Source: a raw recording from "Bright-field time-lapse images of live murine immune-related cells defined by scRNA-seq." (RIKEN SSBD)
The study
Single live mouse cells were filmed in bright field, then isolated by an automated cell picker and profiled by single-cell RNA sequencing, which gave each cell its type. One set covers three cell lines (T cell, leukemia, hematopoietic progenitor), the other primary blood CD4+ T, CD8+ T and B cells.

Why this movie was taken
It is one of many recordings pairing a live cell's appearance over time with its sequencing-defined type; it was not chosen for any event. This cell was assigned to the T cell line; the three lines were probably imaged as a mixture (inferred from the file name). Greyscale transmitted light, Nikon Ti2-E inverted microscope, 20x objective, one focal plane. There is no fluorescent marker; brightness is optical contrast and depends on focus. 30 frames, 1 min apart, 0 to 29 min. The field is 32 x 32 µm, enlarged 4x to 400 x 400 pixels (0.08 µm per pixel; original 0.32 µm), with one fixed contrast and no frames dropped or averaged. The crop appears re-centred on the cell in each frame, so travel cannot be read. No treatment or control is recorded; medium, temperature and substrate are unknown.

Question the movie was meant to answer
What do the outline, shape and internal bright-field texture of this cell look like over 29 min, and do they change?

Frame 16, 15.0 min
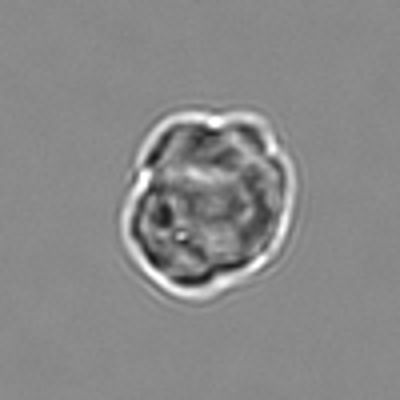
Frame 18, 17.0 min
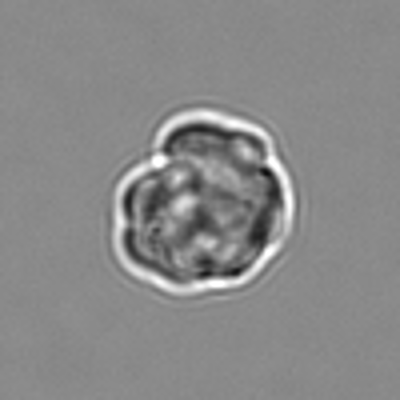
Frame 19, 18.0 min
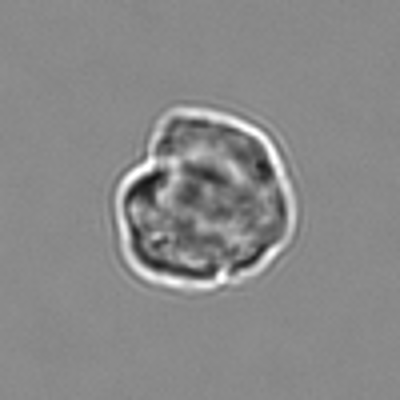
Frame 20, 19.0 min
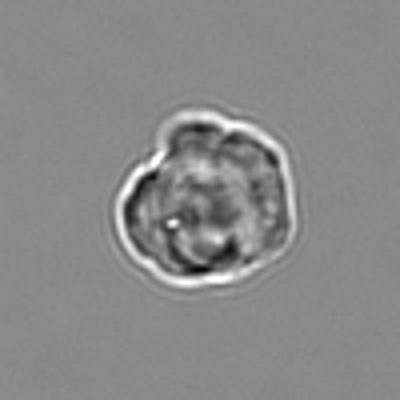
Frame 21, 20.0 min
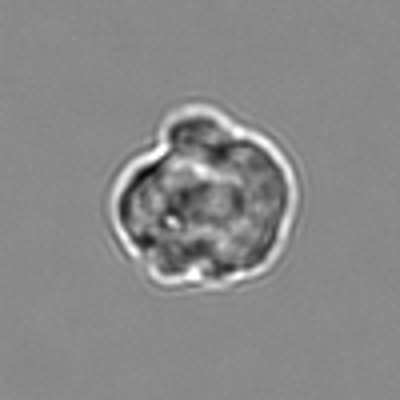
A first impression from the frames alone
One notch outlives many blebs, and lobes repeatedly form next to it. Seen: a notch present from 14 min stays recognisable to about 26 min, while lobes beside it rise, flatten and are replaced at 17, 19-20, 22, 24 and 26 min. Established: a single bleb normally expands and retracts within a minute or two, so a site active for about 12 min needs something longer-lived. Inference: a contracted cortical patch beside persistently weak cortex could be a memory of where to bleb, perhaps early polarity. Between 19 and 23 min the notch creeps along the outline while the refractile dot does not turn with it, which argues against simple rolling.

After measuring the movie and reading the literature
A dent beside repeated bulges on a T cell
In one of four mouse T-line cells examined, a dent was present on the same side of the outline in 15 of 15 consecutive one-minute frames and slowly shifted while bulges came and went around it; whether it is one lasting structure, a dent remade by each bulge, or a lumpy cell rocking cannot be told from this film.

Three tests that the proposed 'memory' needs cannot be run on this film: faster frames to show that the notch is one structure, 3D to exclude rolling, and cortex labels to show contraction. What follows is therefore about shape only, in one cell.

The first reader saw a dent that lasted about 12 min while lobes came and went beside it. The dent is real. Tracing the outline in all 30 frames finds a concavity on the upper left in 15 of 15 frames from 14 to 28 min. Linking notches gives an unbroken 15-frame chain; randomly rotated frames give a median of 5 and a 95th percentile of 7. Shuffling the 14-26 min frames lengthens the mean step from 10.5 to about 19 degrees, so position carries over from minute to minute; before 14 min it does not. With tighter steps and less smoothing, however, the chain breaks, to 9 frames at the finest smoothing.

Its identity is weaker. From 23 min the chain passes between a small bleb's base and a cleft beside a left lobe, and two notches lie close together at 25 and 27 min, just as focus changes at 24-25 min. A lobe is measured clockwise of the notch in 12 of 15 frames, but in 5 of 15 one also lies on the other side, and lobes are defined by notches, so this is not independent evidence.

The argument against rolling is weak. The dot stays put at 19-23 min, but it is internal and had moved about 45 degrees earlier. The rest of the outline turns and reverses with the notch, net -37 against -44 degrees. Rocking of a lumpy cell is not excluded, and a single plane would show it as a drifting notch. One frame a minute could also join separate blebs into one apparent notch. Re-centring could not make it.

My preferred account, an inference, is repeated bulging in one sector, leaving a renewed shoulder beside the rest of the body. Concave flanks are reported to favour new blebs, and the nearest paper opened reports sequential blebs in one membrane region of nocodazole-treated T cells. What is left as new is the 15-frame concavity in one cell with no recorded treatment. A contracted patch has no direct support; the opposite notch expected of a ring is not significant (p=0.13).

The exact pattern appeared in 0 of 5 other movies. Two of five had some lasting surface site: a fixed small bulge on a T-line cell and a drifting bud on a progenitor. Three of five showed no chain above chance, two with imperfect outlines. No general claim about T cells follows.

The record says nothing about this, and no paper was found. It is a measured but probably ordinary case of localised blebbing.

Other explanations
1) Slow turning or rocking of an irregular 3D shape, bringing one or several grooves into profile (about 25%). For: masked outline turned -37 deg against -44 for the notch, and both reversed at 23-26 min; focus changed at 24-25 min. Against: the dot stayed near 200-220 deg at 19-23 min, a weak test because it is internal; several rotation fits are weak. Not decidable without 3D.
2) A lasting contracted cortical patch or partial ring as bleb 'memory' or early polarity (about 10%). For: 15-frame chain, time order matters. Against: opposite-notch excess not significant (7 of 15 frames against 4.9 expected, p=0.13); lobes on both sides; ambiguous identity from 23 min; no label.
3) Tracing or chance linking of unrelated notches (about 5%). Against: rotation and shuffle nulls, direct view. For: chain breaks with 20 deg steps at 0.3 and 0.5 um smoothing; jumps of 26 and 29 deg; positions picked among candidates.

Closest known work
NEAREST, PMC2808253 (opened, passages): nocodazole-treated CCRF-CEM T cells; 'Sequential membrane blebs could extend in one region of the plasma membrane'. Same: successive blebs in one region of a T cell line. Differs: microtubules disrupted, migrating cells; no lasting notch in the passages read. Left as new: only that a notch-like concavity can be followed for 15 frames in 1 cell with no recorded treatment.
PMC9337749 (review, opened, passages): regions of negative curvature and flanks of protrusions harbour more blebs; the reformed cortex's contraction can drive a consecutive bleb. Differs: no 12-15 min notch in the passages read.
PMC5532237 (opened, passages): Dictyostelium under agarose, cell geometry predicts bleb sites in rounded cells. Differs: organism, confinement.
PMC9037949 (opened, passages): cortex gaps and myosin clusters at bleb sites; Dictyostelium, about 30 s recordings.
PMC7588466 (opened, passages): actomyosin-rich structures keep blebs in a restricted region of zebrafish germ cells.
PMC7028084 (opened, passages): blebbing primary T cells with Arp3 knockdown, bleb positions mapped; persistence of a site not found in the passages read.
PMC4328143 (abstract in a check only, not opened): stable-bleb polarity.

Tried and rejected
Threshold segmentation (leaked). Fixed-angle persistence: gone by lag 3. Step limit 20 deg at 0.5 um smoothing: no complete 14-26 min chain. Equatorial ring with opposite notches: p=0.13. Dot as rotation marker: internal and moved earlier, inconclusive. Lobe count as an independent clustering test: circular, with two faulty arcs.

